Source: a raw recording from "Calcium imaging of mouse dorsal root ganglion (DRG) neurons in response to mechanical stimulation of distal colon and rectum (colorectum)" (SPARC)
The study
The authors image dorsal root ganglia (DRG) kept connected to the mouse colorectum ex vivo, stimulate the colorectum mechanically and then chemically, and ask which sensory neurons respond and in which ganglia they lie.

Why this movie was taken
It is one of many recordings made to survey colorectal sensory neurons ganglion by ganglion; nobody chose it for what it shows. It shows the T13 DRG of mouse 20200624 (female, 18.2 weeks, saline group). VGLUT2 sensory neurons express GCaMP6f, brighter when calcium rises. The stimulus, read from the file name, is probably graded colorectal distension (steps from 15 to 60 mmHg); onset times are not recorded. 'Lyr2' may mean a focal layer, but this is not stated. Top: widefield fluorescence, reduced in size. Bottom: the same field, aligned, showing each spot's rise over its baseline relative to its surroundings (black none, white 5%), lightly smoothed in space and time. It hides changes shared by the whole field; movement, focus shifts or debris can also light it up, and rings or crescents are probably dust. 175 frames, about 0 to 35 s (estimated from this mouse's other recordings); one frame in 12 was kept, so brief events can be missed. Scale not recorded. Few of a ganglion's neurons serve the colon.

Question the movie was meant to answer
Do any neurons in this ganglion change their calcium signal during the recording, and if so, where, when and for how long?

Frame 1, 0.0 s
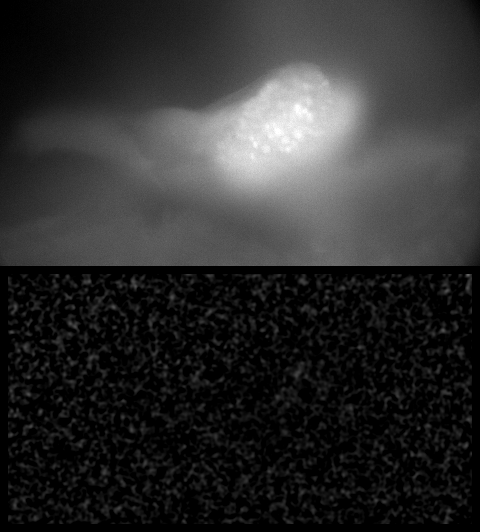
The T13 ganglion holds the cell bodies of sensory neurons whose axons run out to the body wall and viscera and back into the spinal cord. It appears as a swelling packed with round somata, continuous with a paler strand that is probably nerve or root. Each neuron is pseudounipolar: when a stretch-sensitive ending in the colon wall is depolarised, spikes travel along the axon and can invade the soma, opening voltage-gated calcium channels. GCaMP6f turns that calcium entry into brightness, typically rising within a fraction of a second and fading over a second or so once firing stops. Distension, probably the stimulus here, should therefore pick out scattered individual somata. Few are expected, because most T13 neurons serve other targets and colonic afferents in mice are concentrated in thoracolumbar and lumbosacral ganglia.

For now the ganglion seems to be at rest. Some somata are brighter than their neighbours, but this could reflect more indicator, higher resting calcium or better focus, and one frame cannot separate these. The rise map shows similar speckle over ganglion and surrounding tissue; a faint patch over the brighter somata barely exceeds it and has no clear cell outline, so I would not call it a response.

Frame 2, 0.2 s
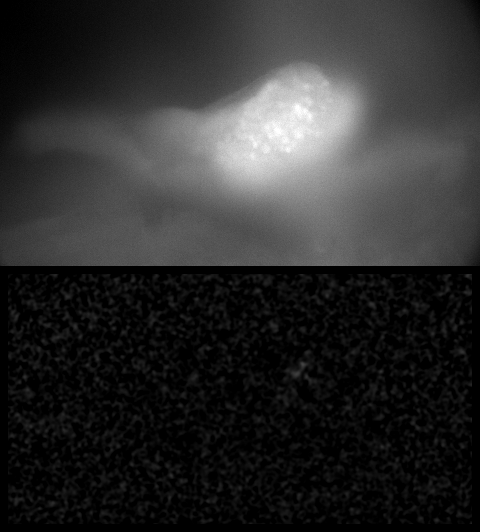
The ganglion is still mostly quiet, but the faint patch over the brightest cluster of somata, on the side away from the paler strand, now deserves more weight than I gave it: it persists in the same place and stands out more clearly, partly because the surrounding speckle has dimmed. It remains a small rise, well short of the 5% ceiling, and breaks into two or three irregular pieces rather than filling one round soma.

A neuron firing a burst should brighten across its whole cell body as calcium enters through voltage-gated channels. The broken shape could come from bright somata shifting slightly, since small displacements of bright cells make large apparent changes, or from weak activity in two closely packed neurons whose glow overlaps. The somata look equally sharp at both moments, so nothing yet points to a focus change. A raised calcium level already decaying when recording began also remains possible. No other part of the ganglion shows a distinct rise.

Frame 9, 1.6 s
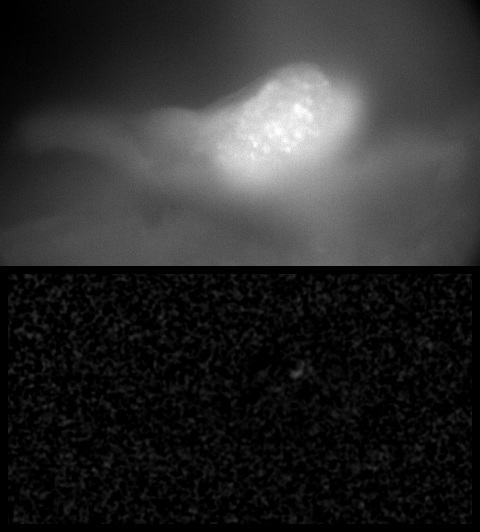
No neuron has clearly begun to fire; the ganglion stays quiet apart from the weak rise in its brightest cluster of somata. That rise has lasted the whole interval without fading, and its broken pieces have drawn together into a small hook, slightly brighter along its lower curve. A single burst already decaying at the start should have dimmed over these 1.4 s as calcium was pumped out and GCaMP6f released it, so that explanation is now less likely.

The hook does not fill one cell body. It joins two sites little more than a soma apart that keep their places from moment to moment, so it may be the blended glow of two adjacent neurons with slightly raised calcium, perhaps from steady low-rate firing. The cluster neither shifts visibly nor changes sharpness over this time, which makes movement a weaker explanation, though a slight tilt or drift in depth of these very bright cells could still contribute. No other soma rises above the background, so there is no sign of a recruited group of afferents.

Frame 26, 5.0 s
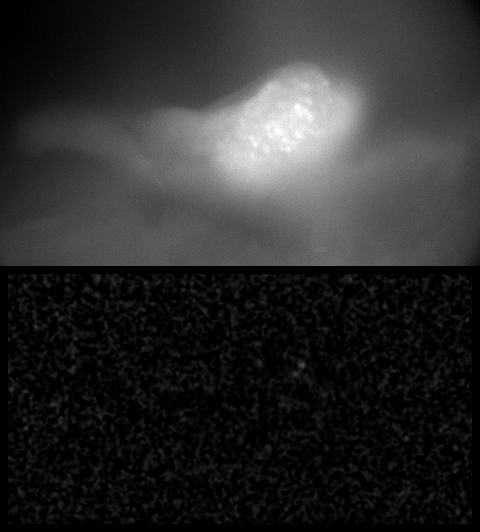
The ganglion stays quiet over these 3.4 s: no soma elsewhere rises above the speckle, and the one weak rise, in the brightest cluster, has neither grown into a response nor gone away. Within that cluster the signal has been redistributed. The lower curve of the hook has dimmed to a small spot, while a second spot little more than a soma away has become slightly the brighter since about 4.4 s, and both remain far below the 5% ceiling.

Two adjacent neurons whose calcium rises and falls separately would do this, and the two sites have kept fixed places while their strengths changed. Neither shows the fast rise and smooth decay of a single GCaMP6f transient, so any firing is weak and ongoing rather than a burst. Slight movement of these bright, closely packed somata is still possible, but the tissue as a whole holds steady, so I would weigh the two readings about equally. Nothing yet suggests that colonic afferents have been recruited.

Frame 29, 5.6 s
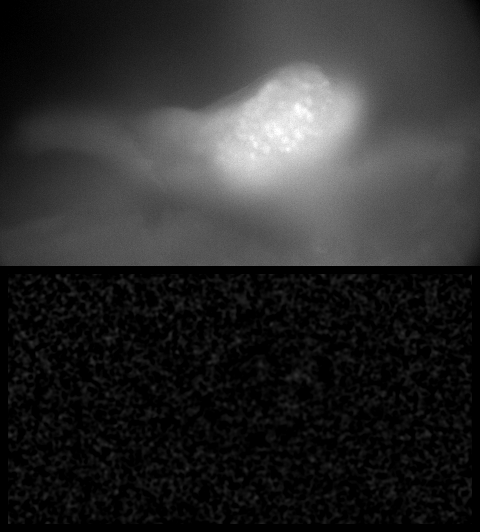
One of the cluster's two weakly bright sites has lost its signal, so no neuron now holds a clear calcium rise. The compact upper spot, the more cell-like of the two at 5.0 s, dims over about half a second and is lost by 5.6 s, while only a faint, ragged patch remains at the lower site, still somewhat above the speckle.

A weakly active neuron that stopped firing would fade like this, as pumps and buffers clear calcium and GCaMP6f releases it. The two neighbours behave differently at the same moment, one falling and the other barely changing, and the tissue neither shifts nor blurs; that favours separate calcium changes over a common movement. The change is only about 1% of the cell's brightness, however, and its onset was not clearly caught, so a small local movement is not excluded. No other soma brightens, so there is still no evidence of recruited colonic afferents.

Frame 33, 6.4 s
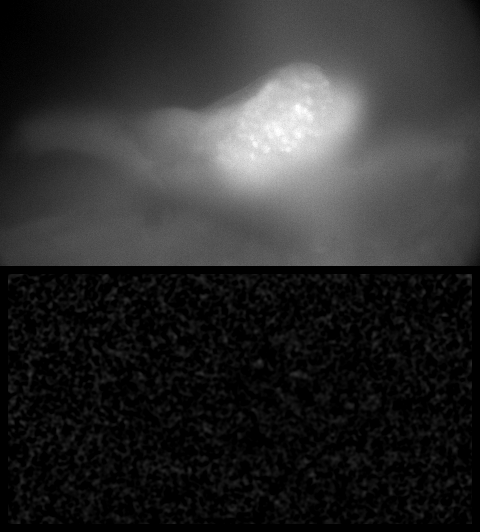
The ganglion remains essentially silent, with no soma showing a calcium rise that stands clearly above the speckle. In the brightest cluster, the ragged patch left at 5.6 s has narrowed into a short, flat bar that persists at about the same faint level, while the upper site stays dark. Calcium entering one neuron should brighten the whole soma, so the bar's shape argues against a clear response; at so faint a level, though, speckle alone can distort the outline of a weakly raised cell.

A second faint spot, nearer the ganglion's margin on the strand side, is visible in the last fraction of a second. It is compact enough to be part of a soma, but it is scarcely brighter than the background and a weak trace was already there at 5.6 s, so I would not call it a new response. If distension is under way, it has not visibly recruited afferents here.

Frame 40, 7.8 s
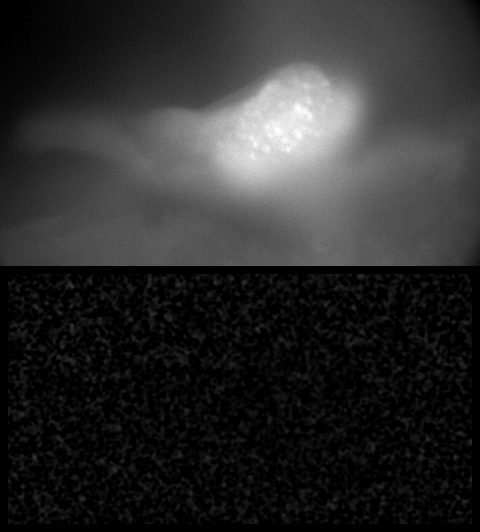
The neuron just below the brightest cluster is probably beginning to take up calcium, although no response stands out on the rise map. From about 7.4 s this single bright soma runs about 1.5% above its earlier level relative to its surroundings, several times its own flicker, while other bright somata stay level. So small a rise could come from a few spikes, and it needs to last before I would call it firing.

The older signals are fading. The weak rise in the cluster lingers until about 7.2 s, then drops to a trace by 7.8 s. The faint spot near the strand-side margin vanished almost at once, so it was probably noise. Another weak, compact spot appears a few soma widths from the cluster toward the strand at about 6.8–7.2 s and is gone by 7.8 s; that brief flicker could be a few spikes in one neuron, but it barely clears the speckle. If the colon is being distended, no group of afferents visibly responds.

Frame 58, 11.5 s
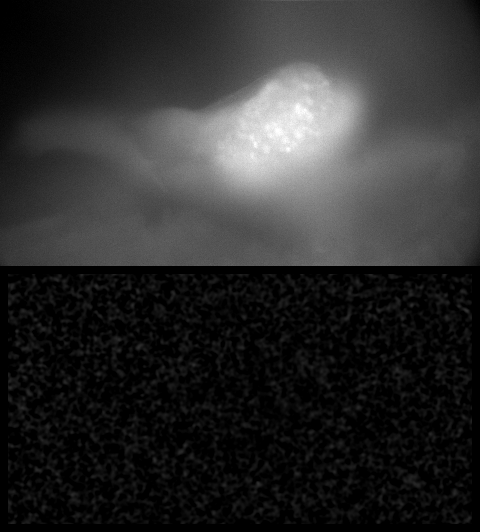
The neuron just below the brightest cluster now holds a weak but definite calcium rise, the ganglion's first cell-shaped signal. Its brightness relative to its surroundings climbs to about 2–2.5% above the early level by 8–10 s, then eases to about 1.7% by 11.5 s. The gain fills one compact soma, and about thirty other bright somata stay within roughly 0.4%, so neither movement nor refocusing explains it well. Low-rate firing, with each spike admitting a little calcium before the last has cleared, would produce such a shallow plateau. The rise map barely shows it, probably because its baseline includes part of the raised level.

Elsewhere the ganglion is quiet. A faint spot near the lower margin at about 9.1 s is gone almost at once, and a small spot returns at the cluster's upper edge around 10.9 s without lasting, so I count neither as firing. Other colonic afferents may be out of focus, below threshold, or spiking too sparsely to detect; distension may also not have begun.

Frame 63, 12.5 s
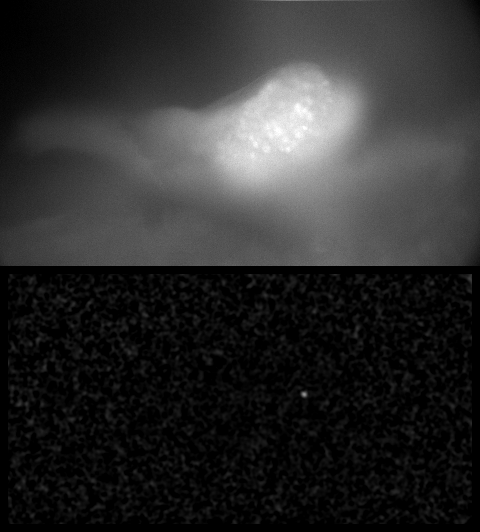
The weakly active neuron below the brightest cluster abruptly steps up its activity, giving this ganglion its first convincing calcium response. A compact, round spot about the size of a single soma appears on the rise map: absent at 12.1 s, weak at 12.3 s and clear at 12.5 s, when it reaches roughly 3%. In fluorescence the soma starts from its small earlier rise and gains nearly 4% more within about half a second. That speed suits a burst or a jump in firing rate, with spikes opening calcium channels faster than GCaMP6f can release what enters; it is slower than the near-instant onset of one spike, so several spikes probably add up.

Movement explains this poorly. The spot fills a rounded area without a dark partner, and the neighbouring bright somata do not light up with it. A faint patch beside the cluster at 11.7–11.9 s had already faded, so it looks unrelated. With no stimulus timing, a distension-sensitive colonic afferent and a spontaneously active neuron remain equally possible.

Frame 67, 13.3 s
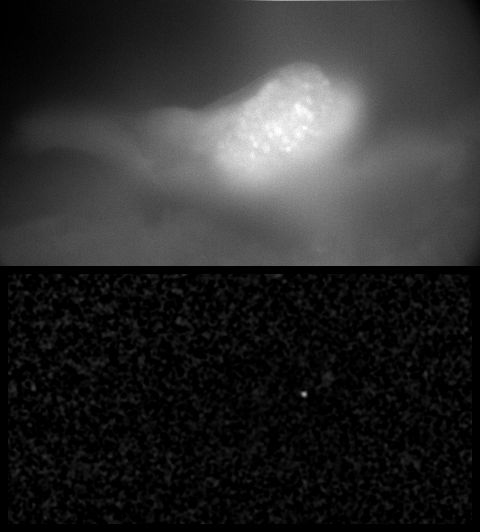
The neuron below the brightest cluster is holding its calcium high, which strengthens the case that it is truly active. Its spot keeps the same place, size and filled round shape throughout these 0.8 s; it peaks at about 12.7 s, dips slightly and ends a little brighter than at 12.5 s. After one brief burst, GCaMP6f would probably have begun to fade steadily by now, so the plateau suggests that spikes are still invading the soma and that calcium entry roughly balances extrusion. Slow clearance in the soma, or the map's temporal smoothing, could also stretch the signal.

No change of focus accompanies it, since the somata stay equally sharp. A faint, diffuse patch appears from about 13.1 s beside the cluster, toward the outer end. It outlines no single cell, so it could be a deeper, out-of-focus neuron or a slight movement, and it is too weak to choose between them. With only one neuron clearly active, distension-driven and spontaneous firing remain indistinguishable.

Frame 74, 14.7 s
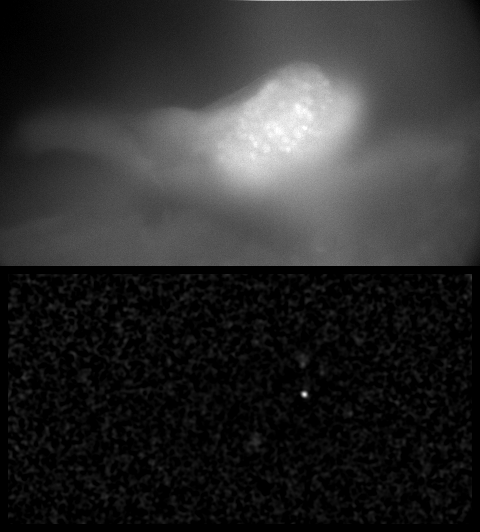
The active neuron below the brightest cluster gains more calcium, so it has probably kept firing rather than recovering from a single burst. Its spot stays fixed and round. It holds near its earlier level to about 13.7 s, dips slightly at 14.1 s, then climbs to just under the 5% ceiling by 14.7 s. More than two seconds after onset, such a climb suggests that fresh spikes are admitting calcium faster than pumps remove it. The somata are no sharper than before, so refocusing does not account for the climb.

Two faint patches emerge from about 14.3 s, one beyond the cluster toward the ganglion's upper margin and one near its lower margin. Both are broader than the active soma, so deep, out-of-focus neurons or slight movement could explain them; I would not count them as recruited cells. The patch toward the outer end has faded. This sustained activity would suit a slowly adapting, distension-sensitive afferent, but ongoing spontaneous firing would look the same.

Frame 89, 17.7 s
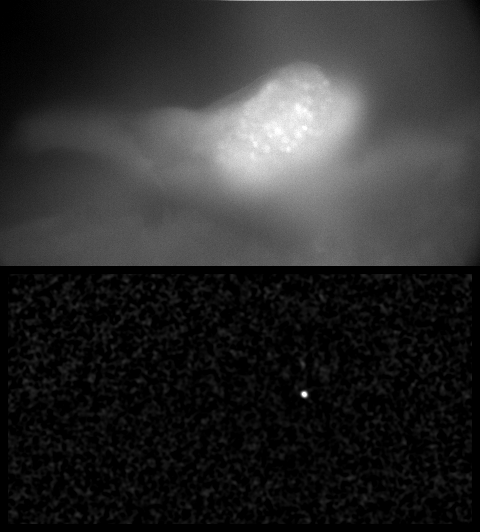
The neuron below the brightest cluster has kept its calcium high for more than five seconds, and its climb is ending in a plateau. Its round spot reaches the map's 5% ceiling by 14.9 s, earlier than its flat white centre at 17.7 s suggests. The fluorescence itself levels off at about 7% above the early level, relative to its surroundings, by around 16 s; the middle of the soma is close to the display's limit, but its dimmer edge slows in the same way. Holding calcium this high probably takes continued spiking, with entry through voltage-gated channels matching extrusion. Sustained calcium loading of a stressed or injured cell could also look like this.

No neighbour has clearly joined it. The diffuse patch near the lower margin fades after about 16 s. The upper one is brightest near 16 s, then shrinks to a faint, curved sliver at the cluster's upper edge, and a broad haze toward the outer end comes and goes around 15 s. Such selective, persistent activity would suit one slowly adapting colonic afferent during maintained distension, but without stimulus timing spontaneous firing remains possible.

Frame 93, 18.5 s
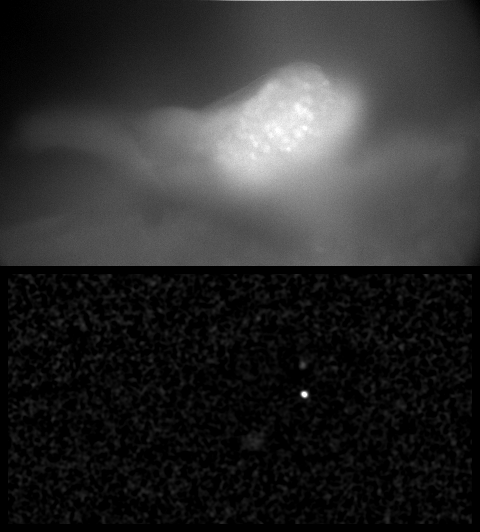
The neuron below the brightest cluster is still strongly active about six seconds after its sharp onset. Its round spot stays at the map's ceiling throughout, and its fluorescence is flat at about 7% above the early level, so calcium entry probably keeps pace with extrusion.

A second neuron may be weakly active at the cluster's upper edge. The sliver left there at 17.7 s fills out by 18.3–18.5 s into a rounded patch about as wide as the active soma, though far dimmer. It lies where a compact spot stood at 5.0 s, and a signal that returns to the same soma-sized place makes my earlier dismissal of it as movement less secure.

A broader, fainter patch returns near the ganglion's lower margin, from a trace at 17.9 s to a clearer signal by 18.1 s, about where one faded earlier. A deep, out-of-focus neuron firing intermittently could look like this. However, both weak patches also emerged together around 14.3 s, and such pairing fits slight tissue movement as well as shared afferent drive. I would call them candidates, not recruited cells.

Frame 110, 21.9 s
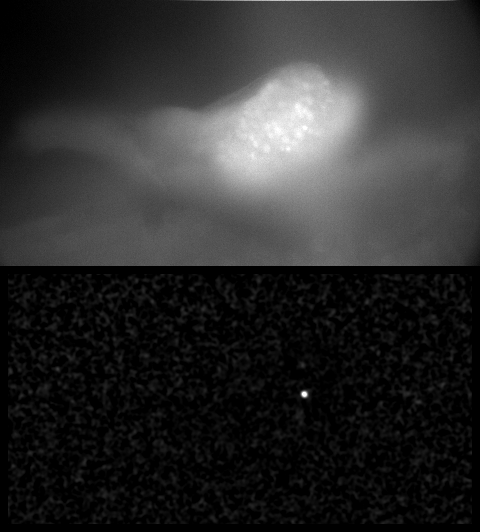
The neuron at the lower edge of the brightest cluster is still strongly active more than nine seconds after onset. Its spot remains at the map's ceiling at every sampled moment, and the saturated area has not widened, as a large further rise would probably make it do. Calcium entry and extrusion therefore seem roughly balanced, which suggests continued firing, although a stressed cell that cannot clear calcium remains possible.

The candidate at the cluster's upper edge has not developed into a clear response. It persists weakly to about 20.1 s, then dims to a trace by 21.9 s. The patch near the ganglion's lower margin is gone by 19.7 s, before the upper one fades. That separation weakens my argument that one shared movement made both, but weak firing in separate neurons and local focus changes still fit. No other soma is recruited, so activity remains confined to one convincing neuron, and its cause, distension or spontaneous firing, stays open.

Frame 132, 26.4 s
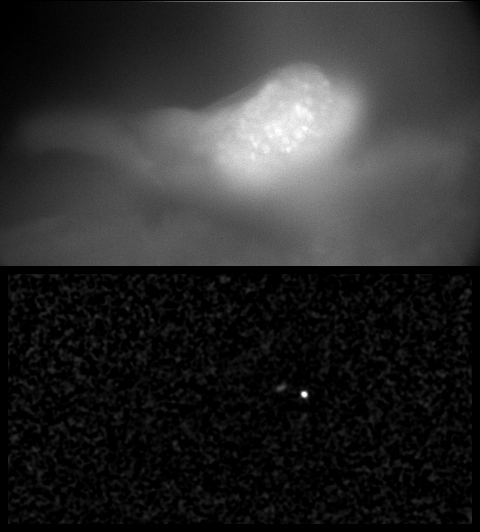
The neuron below the brightest cluster still holds its calcium high nearly 14 seconds after its sharp onset. Its spot stays round, fixed and at the map's ceiling, and its fluorescence shows no decay. A plateau this long argues further against slow clearance after one burst and favours continued firing, probably with calcium entry balanced by extrusion. Impaired calcium handling in a stressed cell could also sustain it.

A second neuron may be starting up a few soma widths away, toward the strand. Its site gains slightly from about 24 s, stands out as a small slanting bar by about 25.9 s and is rising quickly at 26.4 s, when it is about 2% above its level at 20–24 s. Nearby bright somata show no shift that would make such a bar, so one or two neurons beginning to fire is the likelier reading; whether it rounds out should help.

The candidate at the cluster's upper edge stays weakly visible until about 25 s, then drops out as the strand-side site climbs. A faint, broad patch below the active neuron comes and goes from about 22 s, too diffuse to be a focused soma.

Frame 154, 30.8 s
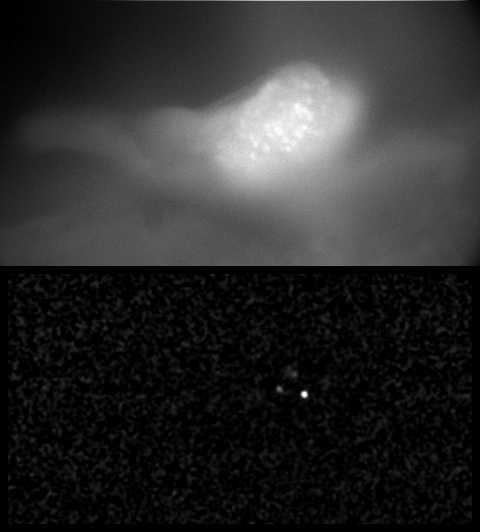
A second neuron is probably now active a few soma widths toward the strand, beside the one that has dominated the recording. Its signal grows from a slanting bar at 26.4 s into a compact, soma-sized spot by 27–28 s, peaks at just over half the map's ceiling at about 28–28.6 s, and eases slightly by 30.8 s. In fluorescence it gains about 3% over its level at 20–24 s in roughly three seconds, slower than the first neuron's jump, as a gradual increase in firing rate would give. It has persisted for more than four seconds at one site with no change in tissue sharpness, so movement is now the weaker explanation.

The first neuron stays at the ceiling, about 18 seconds after onset, through continued firing or impaired handling in a stressed cell.

A third weak rise appears from about 27.4 s in the brightest cluster, where the lower part of the early hook lay, and spreads into a diffuse patch with one brighter spot. The neighbouring upper-edge site, by contrast, has fallen below its earlier level. Opposite changes in two adjacent bright somata could be separate calcium changes or a slight local shift. The staggered onsets give no clear sign of one shared stimulus.

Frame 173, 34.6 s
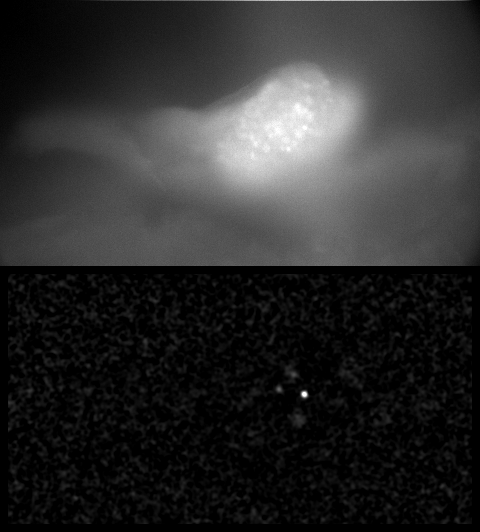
The neuron below the brightest cluster is still strongly active as the recording closes, about 22 seconds after its sharp onset. Its spot stays round, fixed and at the map's ceiling, and its fluorescence is level, so its calcium shows no visible recovery and the full duration is unknown.

The strand-side neuron has held its rise for more than eight seconds in one compact spot, but is slowly dimming: by 34.6 s it has lost roughly a quarter to a third of its peak. Slowing or adapting firing, with extrusion gaining on entry, would do this. That smooth course makes real activity more likely than movement. The weak patch in the brightest cluster also persists, but remains diffuse.

A new broad patch grows close below the active neuron from about 32–33 s. It lies several soma widths from the lower-margin patch seen earlier, so it is a different source, though a faint trace was here at 22–26 s. It is wider than the active soma, as a deep, out-of-focus neuron would look; local movement is also possible.

So one neuron responds convincingly and a second probably does. Without stimulus timing, their activity cannot be tied to distension.

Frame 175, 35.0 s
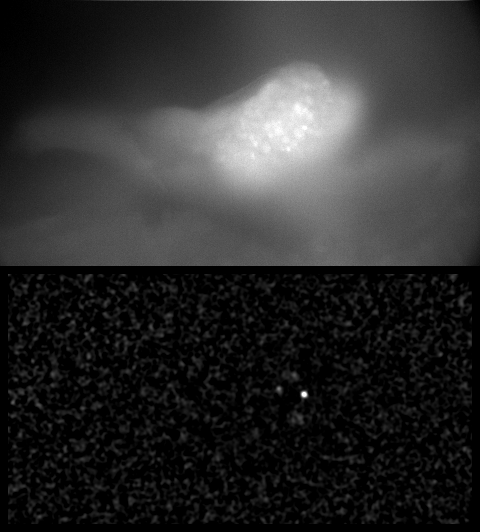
The ganglion ends the recording with one convincing response: the neuron below the brightest cluster still holds its calcium at the map's ceiling, about 22.5 seconds after its sharp onset and nearly 28 after its first weak rise. Its spot stays round and fixed, so continued firing remains likely, but its recovery is never seen here and impaired calcium clearance is not excluded.

The strand-side neuron keeps its compact spot at about the same level, so it remains a probable second active cell. The patches in the cluster and below the active neuron look more broken. Speckle strengthens over ganglion and surrounding tissue alike, probably because smoothing has fewer frames to average at the end, so these last changes need not reflect calcium.

The timing does not look like a simple report of pressure. In similar colorectal preparations graded distension is given as 5 s steps [PMC6513768], whereas the first neuron's calcium stays level for nearly 20 s without steps or gaps. An afferent that fires through the steps and clears calcium slowly could still do this, as could spontaneous firing.

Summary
The T13 ganglion houses pseudounipolar sensory neurons whose axons link the periphery to the spinal cord. Spikes arising in a peripheral ending, or spontaneously, can invade the soma and open voltage-gated calcium channels, which GCaMP6f reports as brightening. In the first 7 s only two adjacent sites in the brightest cluster were weakly bright, changing independently; this may be faint activity or slight movement. From about 7.4 s one neuron just below the cluster rose by about 2%, then jumped nearly 4% more at 12.1–12.5 s, reached the map's 5% ceiling by 14.9 s and levelled off by about 16 s at roughly 7% above its early level. It stayed there to 35.0 s, so continued firing with calcium entry balancing extrusion is likely, though impaired clearance could look similar. A second neuron, toward the strand, probably became active from about 24–26 s, peaked near 28 s and slowly declined. Weaker, diffuse patches came and went.

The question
Yes: one neuron below the brightest cluster shows a weak calcium rise from about 7.4 s and a strong one from about 12.1 s to the end, at least 22.5 s. The movie answers this clearly for that cell, with 8–10 s showing the early rise, 12.1–12.5 s the jump, 14.9 s the ceiling, and 17.7, 21.9 and 35.0 s the plateau. A second neuron toward the strand (about 24–35 s, peak near 3%) is probable. Two sites in the brightest cluster change by about 1–2% in the same places more than once, and are possible. Two broad patches, one near the lower margin (about 14–19 s) and a separate one below the active neuron (clearest from 33 s), are less certain. Recovery is not seen, brief or out-of-focus responses may be missed, and nothing here ties the activity to distension.

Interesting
1. The active neuron shows no recovery for over 22 s and does not follow steps. In another mouse's T13 distension recording, four pulses of about 5 s are plain, mostly as tissue movement; no such pattern appears here. In this mouse's mucosal-flow recording of the same field, the same soma starts high, holds to about 15 s and then declines over about 10 s. So it can clear calcium, and its long plateaus are not specific to distension. Spontaneous or outlasting firing is my leading guess, with moderate confidence; about 10% of DRG neurons were classed as spontaneously active in control mice in vivo [PMC11017743]. A stimulus-free recording, then lidocaine on the nerve, would test it, although lidocaine there cannot stop firing that starts in the soma.

2. Its calcium rises in stages: a low level from about 7.4 s, a jump at 12.1–12.5 s, and a further climb at 14–16 s. The first two are about 5 s apart, as pressure steps might be, but no later steps follow. Confidence in the stages is good and in the cause low. A full-rate trace aligned to pressure would test it.

3. The strand-side neuron starts 12–14 s after the first neuron's jump. It could be a higher-threshold afferent, an independently active cell, or one influenced through satellite glia; gap-junction coupling among these cells raises DRG excitability after colonic inflammation [PMC4602093], but this mouse is from the saline group. Confidence in the activity is moderate and in any link low. Repeated stimulation should show whether the order recurs; gap-junction block would test coupling.

